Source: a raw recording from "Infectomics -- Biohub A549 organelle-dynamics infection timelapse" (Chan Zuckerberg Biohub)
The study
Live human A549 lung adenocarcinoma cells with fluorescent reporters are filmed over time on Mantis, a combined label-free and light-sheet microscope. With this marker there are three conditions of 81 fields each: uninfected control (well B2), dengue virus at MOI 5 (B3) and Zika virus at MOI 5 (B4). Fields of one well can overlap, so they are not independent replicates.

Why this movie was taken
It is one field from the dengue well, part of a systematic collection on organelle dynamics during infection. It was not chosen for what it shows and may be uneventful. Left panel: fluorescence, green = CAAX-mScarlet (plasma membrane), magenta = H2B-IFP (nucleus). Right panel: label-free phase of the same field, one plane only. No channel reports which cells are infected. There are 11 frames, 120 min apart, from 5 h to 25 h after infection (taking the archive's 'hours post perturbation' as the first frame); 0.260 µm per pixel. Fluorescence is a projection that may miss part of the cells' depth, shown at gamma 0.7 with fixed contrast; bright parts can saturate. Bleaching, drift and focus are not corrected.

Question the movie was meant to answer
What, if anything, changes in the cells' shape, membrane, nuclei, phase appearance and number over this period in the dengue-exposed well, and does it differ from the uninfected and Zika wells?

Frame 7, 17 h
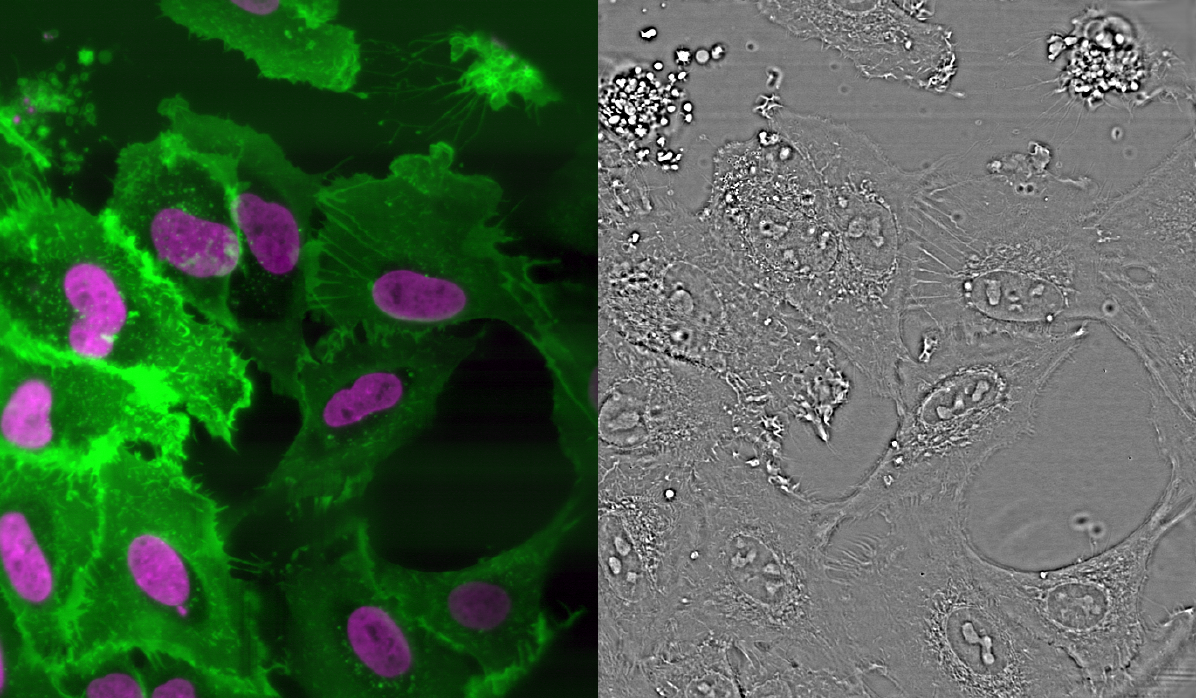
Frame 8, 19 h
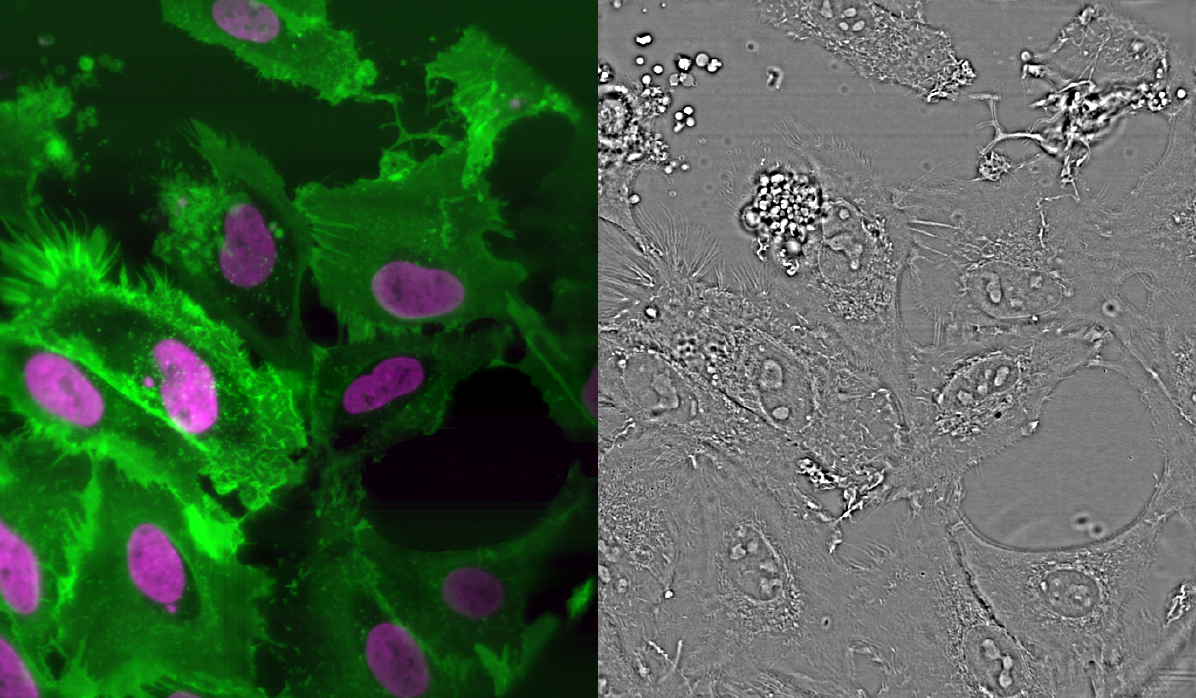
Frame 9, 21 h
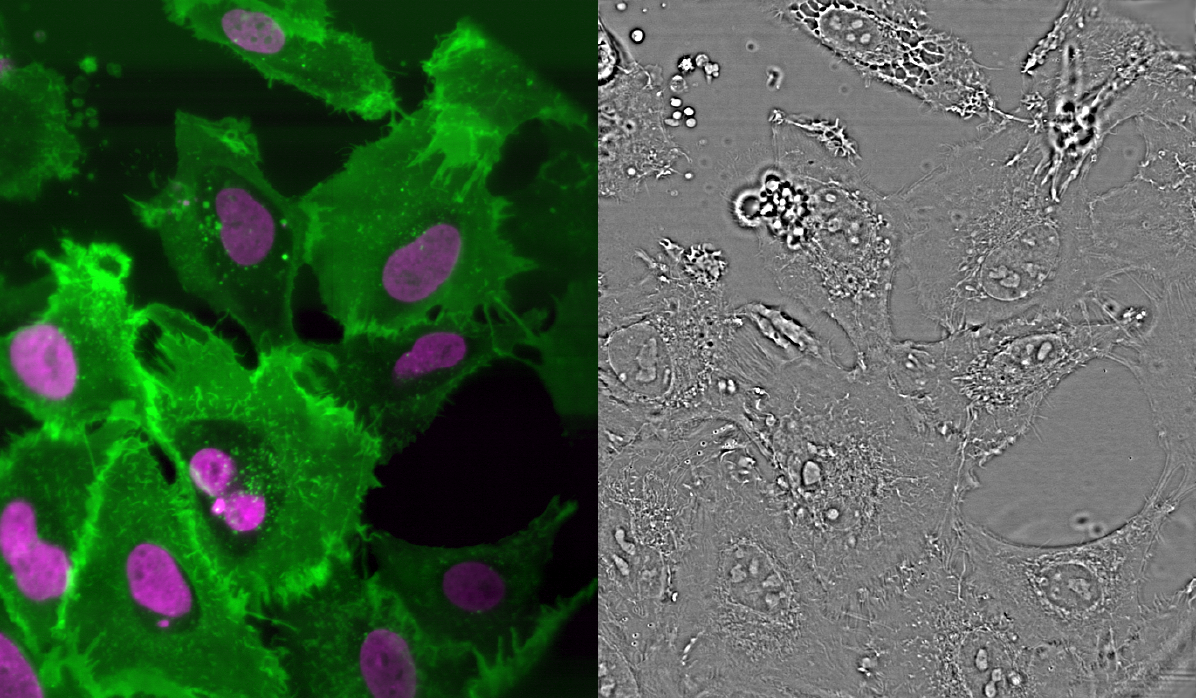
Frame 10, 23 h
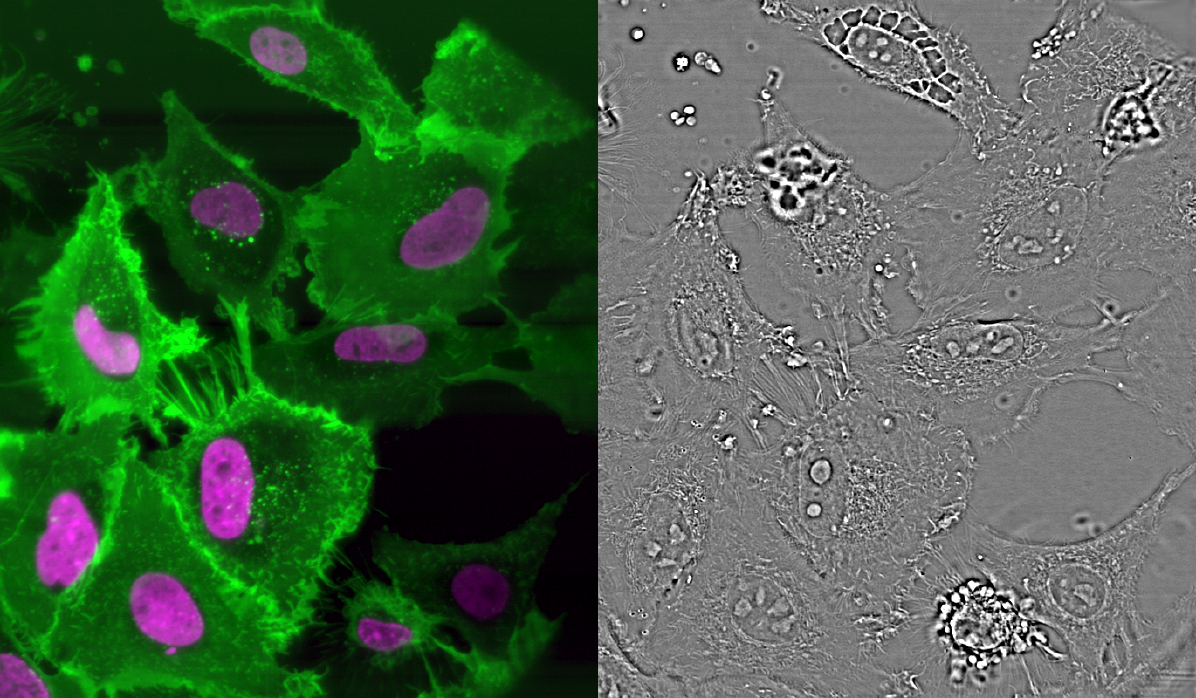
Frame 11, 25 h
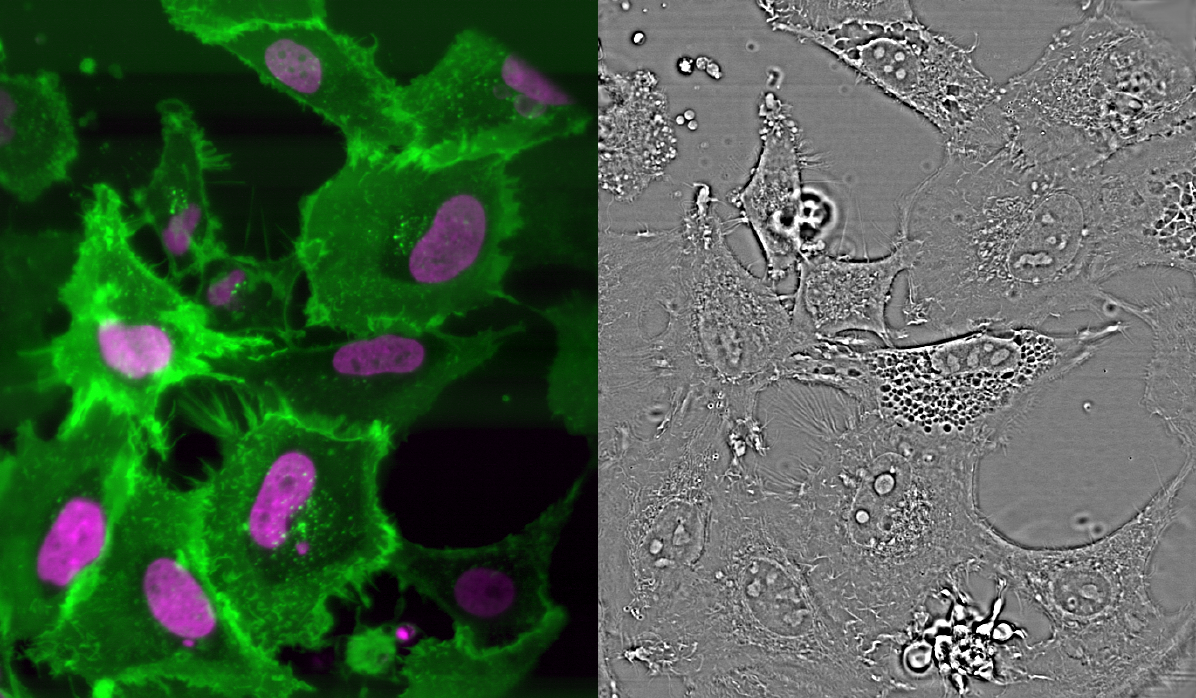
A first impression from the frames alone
A foam of vacuoles forms, coarsens and clears in one living cell within about 4 h. The top cell looks ordinary in phase at 19 h. At 21 h it is packed with small compartments, at 23 h it holds fewer and larger ones, and at 25 h most are gone. Its nucleus stays intact and the cell stays attached. CAAX does not outline the compartments, so they carry little of this inner-leaflet plasma membrane probe. Vacuoles can arise by swelling of endosomes or lysosomes, by ER dilation, or from macropinosomes that have lost the probe; the source here is unknown. Fusion and later shrinkage is an inference from three time points. The notes did not see this foam in three uninfected fields, one Zika field or another dengue field, so it may be rare and need not be viral.

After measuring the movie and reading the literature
Vacuoles fill living cells; one partly recovers
In one dengue-exposed field, three attached lung cancer cells were seen full of bubble-like vacuoles late in the film, and in the one cell that could be followed further the bubbles looked larger two hours later and partly gone after four; whether the virus causes this is untested.

What could not be tested comes first: whether these cells are infected, which membrane swells, whether vacuoles fuse, and whether a phase z-stack would show the same loss. Without these, a viral cause and a mechanism remain open.

What is seen is solid. The top cell has ordinary granular cytoplasm at 19 h, is packed with phase-dark, bright-walled compartments at 21 h, has a ring of larger-looking ones at 23 h and a remnant at 25 h. Nuclear position, area, intensity and nucleoli show that it is one cell. The first reader missed a second cell, ordinary at 23 h and filled with roughly 2 µm vacuoles at 25 h, and a third, edge-cut foamy cell at 25 h. So foam is seen in 3 cells of one field; onset in 2 of 2 cells caught across it; later change in 1 of 1.

Coarsening is less secure than it looks. Counts from 21 to 23 h fall at two segmentation settings (28 to 21, 26 to 16) at flat area, but rise at the third (11 to 14), which loses small vacuoles; medians rise at all three, barely at one. Loss of area by 25 h appears at every setting, but foam remains, so 'clears' is too strong.

Raw-data handling: phase is one plane, so vacuoles leaving it could mimic part of the loss; it is not a projection, so overlap cannot create the foam. The fluorescence is a projection, which can hide thin CAAX rings, and cell 2 has a small positive CAAX-phase correlation (0.16, about 3 SD), so absence of the probe is not shown. Two-hour sampling cannot separate fusion from growth with loss. Clipped contrast affects threshold-based areas. Cropping truncates early counts.

No compact foam was found in 0 of 5 other movies, including 0 of 2 uninfected, but most frames were viewed at reduced scale, and the detector misses known coarse foam. One of 3 dengue fields against 0 of 2 uninfected does not show a difference. Dying cells and debris near by offer a non-viral rival.

The record reports nothing on this. The nearest paper opened, PMC6971992, describes ER-derived vacuoles and paraptosis-like death in Zika infection; PMC11581322 and PMC10803372 describe transient or reversible endo-lysosomal vacuoles in other settings. What is left as new is the time order, with partial loss, in one dengue-exposed A549 cell: a new case of a known kind. It needs 5 min imaging with ER, LAMP1, dextran and viral antigen labels, and blind scoring of all fields.

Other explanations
1. Focus, phase reconstruction or plane effect: about 5% for the foam itself; against, discrete compartments confined to single cells with sharp neighbours. For the partial loss at 25 h, vacuoles leaving the plane is a live rival (about 20%): no z-stack is available.
2. Different cell at 25 h: about 2%; against, nuclear continuity.
3. Dilated ER, paraptosis type: for, flavivirus literature and perinuclear packing; against, cell 1 shows no death in view, though the film ends at 25 h.
4. Endo-lysosome or macropinosome swelling: for, reversible vacuolation known in drug-treated cells; no marker here.
5. Plasma-membrane vacuoles keeping the probe: no rings by eye, but the small positive CAAX correlation in cell 2 means some probe is not excluded.
6. Swollen mitochondria: against, a fine network persists beside cell 1's vacuoles; not visible in cell 2, so untested there.
7. Local non-viral cause (light, debris uptake, dying neighbours): not excluded, about 50%; dying cells and debris are near by; against, another dengue field has dying cells without foam.
8. Growth of some and loss of other vacuoles without fusion: not separable at 2 h sampling.

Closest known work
Nearest opened: PMC6971992, a review reporting, from time-lapse and electron microscopy, extensive ER-derived vacuoles in Zika-infected cells that end in paraptosis-like death. Same: flavivirus setting, cytoplasm packed with vacuoles. Differs: Zika, identified source, death; here dengue-exposed, source unknown, partial loss in one cell. The primary paper (Monel 2017, PMC5470047) was tried and not available.
PMC11581322 (opened): BK polyomavirus; transient vacuoles in a fraction of cells, endo-lysosomal, without gross cytopathic effect. Differs: other virus, very high dose, early entry effect.
PMC10803372 (opened): PIKfyve/p38-inhibitor vacuolation in lines including A549; most cells normal within 8 h of washout (DU145 shown). Differs: drug-induced.
PMC7508361 (opened): Zika vacuolization in human myoblasts. PMC9555206 (opened): vacuoles in 217 of 247 Zika-infected neural progenitors.
PMC8121593 (not opened): dengue exposure vacuolizes monocytic phagocytes.
Left as new: a time order of onset, apparent coarsening and partial loss in one dengue-exposed A549 cell. Not found in ten searches, which match titles and abstracts only.

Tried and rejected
Tests that could not be run: phase z-stack, infection marker, organelle markers, finer time sampling, all 81 fields per well. Detector 1 did not separate foam from granular cytoplasm. Detector 2 finds small foam but misses the known coarse foam. Segmentation 1 included nucleus and background; segmentation 2 returned nothing because its wall criterion was too strict; segmentation 3 is reported at all three settings, one of which goes against the falling count. Apparent CAAX rings near the top-right nucleus failed as a positive control (r 0.02).
My first report claimed near-constant area and falling number without giving the contrary setting; that is narrowed here, and the probability of a dengue cause is lowered from 55% to 45%.

